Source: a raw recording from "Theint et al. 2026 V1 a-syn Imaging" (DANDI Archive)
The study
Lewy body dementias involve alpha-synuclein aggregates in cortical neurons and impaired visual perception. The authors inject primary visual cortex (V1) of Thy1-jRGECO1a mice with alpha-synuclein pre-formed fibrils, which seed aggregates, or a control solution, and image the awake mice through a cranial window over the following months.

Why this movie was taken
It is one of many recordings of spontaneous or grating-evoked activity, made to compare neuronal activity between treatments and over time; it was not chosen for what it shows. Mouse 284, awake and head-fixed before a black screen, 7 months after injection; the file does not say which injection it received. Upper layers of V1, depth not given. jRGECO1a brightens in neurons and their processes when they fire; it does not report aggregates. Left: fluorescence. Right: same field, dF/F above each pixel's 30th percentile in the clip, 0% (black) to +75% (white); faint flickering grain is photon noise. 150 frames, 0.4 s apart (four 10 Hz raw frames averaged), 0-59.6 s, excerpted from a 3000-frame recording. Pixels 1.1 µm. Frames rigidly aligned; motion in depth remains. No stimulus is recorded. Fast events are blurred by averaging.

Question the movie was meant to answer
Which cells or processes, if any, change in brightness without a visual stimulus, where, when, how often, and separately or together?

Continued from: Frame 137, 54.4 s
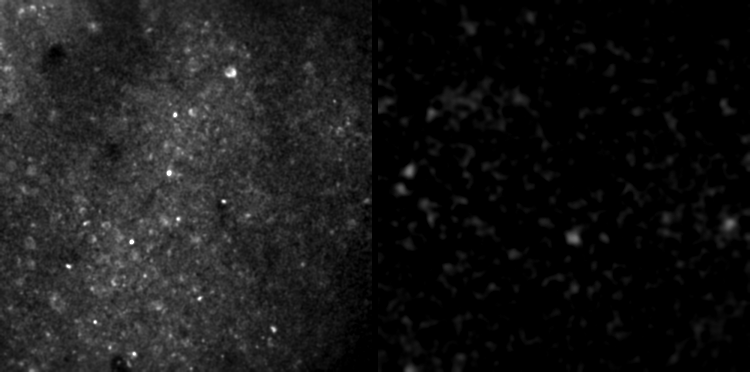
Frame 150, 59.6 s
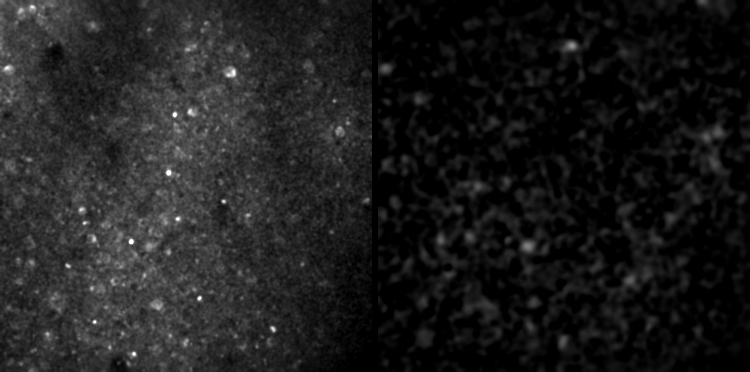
The network ends the clip in sparse firing, with one repeat burst and a series of weaker, changing participants. At 54.8 s it reaches its quietest moment. At 55.2 s the soma beside the upper-central punctum fires largely alone, brightening clearly in raw fluorescence, and is back near baseline by 56.0 s. The left-side neuron, already weak after its 53.6 s burst, fires again at 56.0 s as lower-left neuropil rises, with its upper-left-edge partner only weakly raised. It stays high at 56.4 s, when a right-side and an upper-left cell also brighten, and is only modestly raised at 56.8 and 58.0 s.

At 58.8 s, with neuropil low, an upper-left soma with a nucleus-sparing ring becomes the main response, is weaker at 59.2 s and is off by 59.6 s. Now only modest spots remain, including one in the central cluster and a ringed right-side soma that also fired at 22.4, 40.4 and 44.4 s.

Across the minute, neurons repeatedly burst at their own times, often within loosely shared windows that coincide with raised neuropil. The sharp puncta stay steady throughout, so focus changes are unlikely to have created these events, though one minute is short for judging synchrony. Nothing here identifies the injection.

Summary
In upper-layer V1, Thy1-driven excitatory neurons carry jRGECO1a, which brightens as spikes admit calcium and fades as calcium is cleared. With no recorded stimulus, recurrent, thalamic or state-related drive probably sustains the firing. Quiet spells (9.6, 24.8, 36.4, 49.6, 54.8 s) alternate with brief bursts in single neurons. The most persistent repeater is one left-side neuron, which bursts strongly at 4.8, 16.4, 34.0, 37.2, 50.8, 53.6 and 56.0 s. Other strong bursts include a lower-right soma at 16.4 s, two left-side cells at 23.6 s, an upper-left-edge cell at 26.8, 29.6 and 44.4 s, and a central-cluster soma at 38.8 and 42.4 s. Looser groups form at 10.8, 14.4, 16.4, 29.6–30.0, 34.4–34.8, 42.0 and 44.8–45.6 s, usually with raised neuropil, but their members start and stop at different times. Bright cells typically lose about half their signal per 0.4 s frame, which the sensor's fast decay in Thy1 lines (half-time 110–180 ms in V1 [PMC6181368]) readily allows; slower fades suggest continued spiking. Sharp puncta hold their brightness to within a few percent, with no link to neuropil, so field-wide refocusing explains little of the turnover. Activity ends sparse and weak.

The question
Yes: soma-sized profiles across the field brighten without a stimulus, most conspicuously at the left edge, in the central cluster and in the lower field. About 200 events rise more than 30% above baseline in the minute, across roughly 160 candidate profiles; over 90% last one or two frames. Several cells repeat: the left-side neuron (seven strong bursts), the upper-right cell (0.8–53.2 s), the upper-left-edge cell, the ringed lower-right soma (16.4, 30.0, 42.0, 44.8 s), the lower-field soma (1.6, 30.8, 44.8 s) and the central soma (10.8, 38.8, 42.0 s). Cells fire alone (38.8, 55.2 s) and in groups. The number active together varies more than when each cell's trace is shifted randomly in time, and it rises and falls with the neuropil, so the groups exceed chance, although incompletely removed neuropil could inflate this. No fixed order is visible. One minute of one mouse with an undisclosed injection cannot show a treatment effect.

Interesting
1. Two neurons about 160 µm apart, the left-side repeater and a cell at the extreme upper left edge (not the one that bursts at 29.6 and 44.4 s), start strong bursts together at 4.8, 34.0 and 53.6 s and correlate at 0.73, far above time-shifted traces. They may share an input, though the left-side neuron also fires without it. Confidence that the pairing is real is moderate. By contrast, adjacent right-side cells and central-cluster members that seem to take turns are not anticorrelated beyond chance, so local inhibition is not supported. Correlations over all 3000 frames would test both.

2. Neuropil rises accompany most group events and collapse within a frame or two, which suggests brief shared volleys; neuropil in mouse V1 is coherent over at least 200 µm [PMC5519560]. Another spontaneous recording from this mouse shows a weaker version. Arousal is one candidate driver, but in darkness V1 excitatory neurons are largely unresponsive to locomotion [PMC5030095]. Confidence in a shared signal is fairly high and in its source low. Pupil and running measurements would help.

3. The brightest cell and sharp puncta stay bright with little dF/F. The cell may be calcium-loaded, overexpressing sensor or rarely spiking; the puncta are probably lysosomal jRGECO1a, a known property of this sensor [PMC4846379], or lipofuscin. Confidence that their brightness is mostly not firing is high, but its cause here is unknown. Spectral imaging, then lysosomal and phospho-synuclein staining of the same cells, could distinguish these.

